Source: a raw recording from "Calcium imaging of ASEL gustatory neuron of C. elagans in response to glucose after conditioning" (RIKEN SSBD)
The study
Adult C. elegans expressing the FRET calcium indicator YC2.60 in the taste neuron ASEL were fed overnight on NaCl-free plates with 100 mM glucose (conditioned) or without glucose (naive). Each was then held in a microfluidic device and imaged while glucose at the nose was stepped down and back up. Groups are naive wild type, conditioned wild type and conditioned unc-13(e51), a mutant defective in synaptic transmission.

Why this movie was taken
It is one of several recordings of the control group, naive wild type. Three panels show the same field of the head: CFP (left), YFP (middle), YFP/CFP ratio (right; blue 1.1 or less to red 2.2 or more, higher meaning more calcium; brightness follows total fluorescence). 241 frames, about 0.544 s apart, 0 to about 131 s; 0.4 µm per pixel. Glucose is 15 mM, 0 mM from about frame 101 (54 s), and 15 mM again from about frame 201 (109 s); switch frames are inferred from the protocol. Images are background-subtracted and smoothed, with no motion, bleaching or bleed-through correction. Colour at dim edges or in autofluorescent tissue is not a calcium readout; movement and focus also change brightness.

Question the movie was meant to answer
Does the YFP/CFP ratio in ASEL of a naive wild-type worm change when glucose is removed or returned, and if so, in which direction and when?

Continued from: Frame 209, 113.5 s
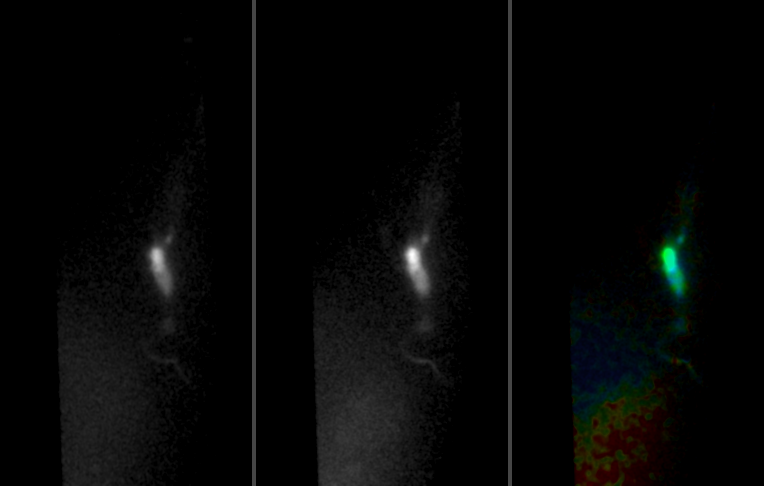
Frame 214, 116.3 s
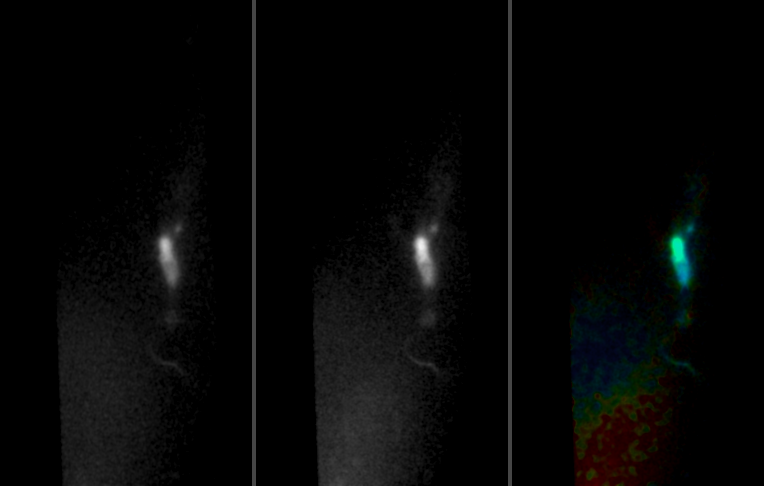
ASEL's calcium keeps falling after the inferred return of glucose, as expected if the upstep reduces the drive that glucose removal had raised. The rounded front of the cell body eases from about 1.55 to 1.5, with part of the drop by 114.1 s and a slower decline after that. The narrower rear ends near 1.35 to 1.4, close to its resting level, and the thin fibre also loses its higher patches. Fewer open voltage-gated channels would let pumps gain along the cell, with the thinner parts again nearer rest than the front.

The cell body advances while the fibre bends but stays nearly in place, so the head tissue is probably lengthening or tilting. Much of the front's early change precedes most of this shift, but CFP does not clearly brighten. The decline has now lasted about seven seconds after the switch, which modestly strengthens a response. However, the front has only reached the level of its dip at 102.6 s, so another fluctuation remains possible.

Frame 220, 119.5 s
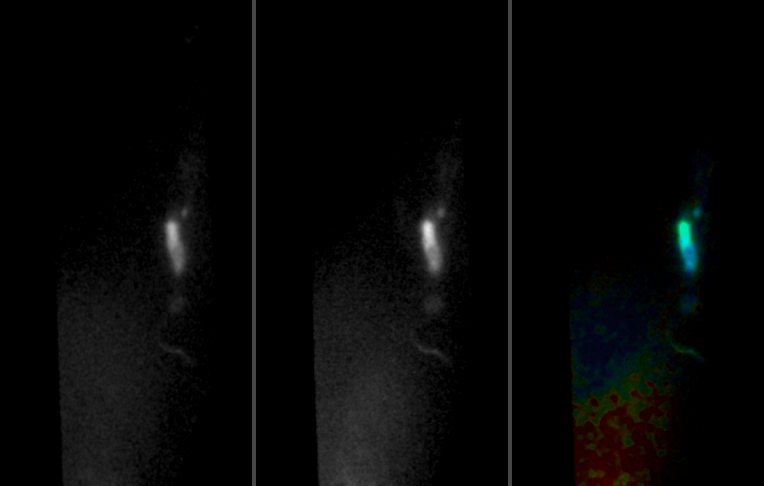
ASEL's calcium stops falling for now in the returned 15 mM glucose, with entry and pumping probably close to balance. The rounded front of the cell body dips to about 1.45 at 117.4 s, returns to about 1.5 a second later and ends there, so this is only flicker. The narrower rear stays near 1.35 to 1.4, already close to rest, while the front still holds part of the rise that followed glucose removal. The thin fibre's small gain at the end is too dim to count.

ASEL retreats slightly, then moves forward mainly after 118.4 s. This time the cell body, round spot and fibre advance by similar amounts, so the head is mostly sliding as a unit rather than stretching locally. The front's ratio barely responds to this shift. Ten seconds after the inferred switch, the partial decline has persisted but not deepened, so it still cannot be separated from the earlier fluctuations.

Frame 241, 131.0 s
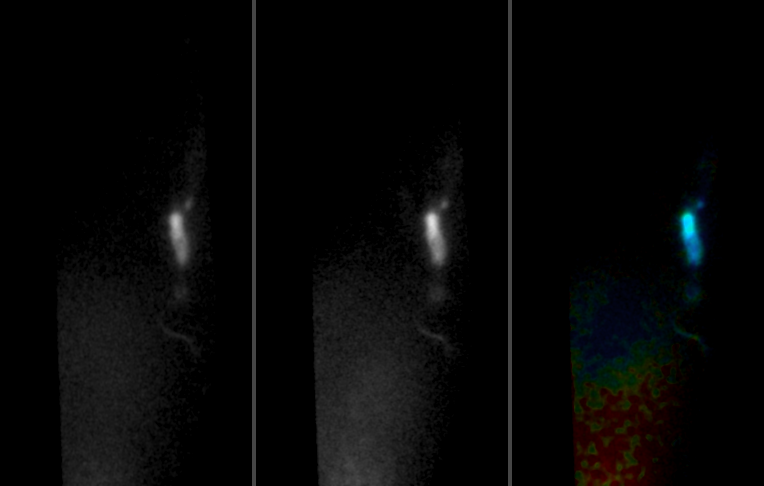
ASEL's calcium resumes falling in the returned 15 mM glucose and reaches rest as the recording ends. The ratio in the rounded front of the cell body drops from about 1.45 to 1.4 by 123.4 s and just under 1.4 by 125 s, then stays level, while the narrower rear settles near 1.3. The front is now clearly below its dip at 102 to 104 s and has not rebounded, so the 119.5 s pause was temporary and a response to glucose return looks more likely. Calcium entry has probably weakened enough for pumps to clear the excess.

The head retreats and then advances, and the fibre advances more than the cell body, so the tissue between them shortens; the ratio stays low through both movements. CFP brightens slightly as YFP dims slightly up to 127 s. The final ratio matches the level held before glucose removal rather than falling below it, so bleaching has not noticeably shifted the ratio.

In this naive worm, calcium rose steeply at glucose removal and fell slowly after its return. An off-type response is likely: the rise began within about half a second of the inferred switch, was about half again as large as the spontaneous transient, and lasted far longer. The link to glucose return is weaker, because the signal was already declining unevenly.

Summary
ASEL turns chemical input at the nose into voltage changes. Depolarisation probably opens calcium channels, including L-type EGL-19 known in its dendrite, cell body and axon (PMC6401061), and pumps restore rest; the YC2.60 ratio follows the balance. In constant 15 mM glucose, the front of the cell body started near 1.4. It rose without a switch from about 3 s, peaked near 1.7 to 1.75 at 6 to 6.6 s, after an earlier and higher peak in the rear and fibre. It fell to about 1.4 by 24 s and settled near 1.35 from 32 to 54 s.

At the inferred removal it stepped up between 54.6 and 55.1 s, reached about 1.6 by 55.7 s and held 1.85 to 1.9 from 59.5 to 68 s. The cell then stayed raised in zero glucose while declining unevenly, with about 1.6 at 97.2 s, a dip to 1.5 at 102 to 104 s and a rebound to 1.65 at 108.6 s. After the inferred return at 109 s, the ratio fell to 1.5 by 116 s, paused, and ended at the pre-removal level, just below 1.4. Head movement repeatedly shifted the cell but does not explain these large changes, and the recovery to baseline leaves little room for ratio drift from bleaching.

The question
Answered for removal, partly for return. ASEL's ratio rises within about half a second of the inferred removal and peaks some 5 s later. CFP dims while YFP brightens with almost no initial head movement, so the calcium rise is convincing. The unprompted transient at 3 to 19 s was about two-thirds as large and much briefer. Coincidence is unlikely, because three other naive recordings, one conditioned wild-type and one conditioned unc-13 recording all rise within about a second of the same switch.

After return, the ratio falls from about 1.65 at 108.6 s to baseline by about 125 s, and CFP brightens during the first five seconds while YFP holds. This suggests an opposite response, but an equally steep dip came before the switch. The other recordings also fall to low values by the end, one naive worm after a further transient. Inferred switch frames prevent exact latencies.

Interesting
1. ASEL rises unprompted at 3 to 19 s. The three other naive recordings also fluctuate in constant glucose, whereas the one unc-13 recording examined is nearly flat before removal. Synaptic input may therefore drive part of this activity, though that worm was also glucose-conditioned. A reaction to excitation light, loading or head movement is possible too. Naive unc-13 worms and delayed illumination would separate these.

2. Calcium stays raised in zero glucose and dips, then rebounds, at 102 to 108.6 s. Maintained drive with slow adaptation is likely; the rebound, about 0.15, is real in size but its cause is unknown. The conditioned unc-13 recording also shows a sustained rise, so the response probably does not need UNC-13-dependent synaptic transmission, at least after conditioning. Neuropeptide-release mutants such as unc-31 and osmotically matched sorbitol steps could test indirect input and osmotic effects.

3. The narrower rear and the fibre rise at least as early as the rounded front and recover before it after both rises, as expected if small volumes fill and clear faster, or if channels are unevenly distributed. The fibre steps up with the cell body, and two other naive worms show a similar fibre behind the soma, so it is probably an ASEL neurite. Confocal imaging with a calcium-insensitive marker in ASEL would test this.

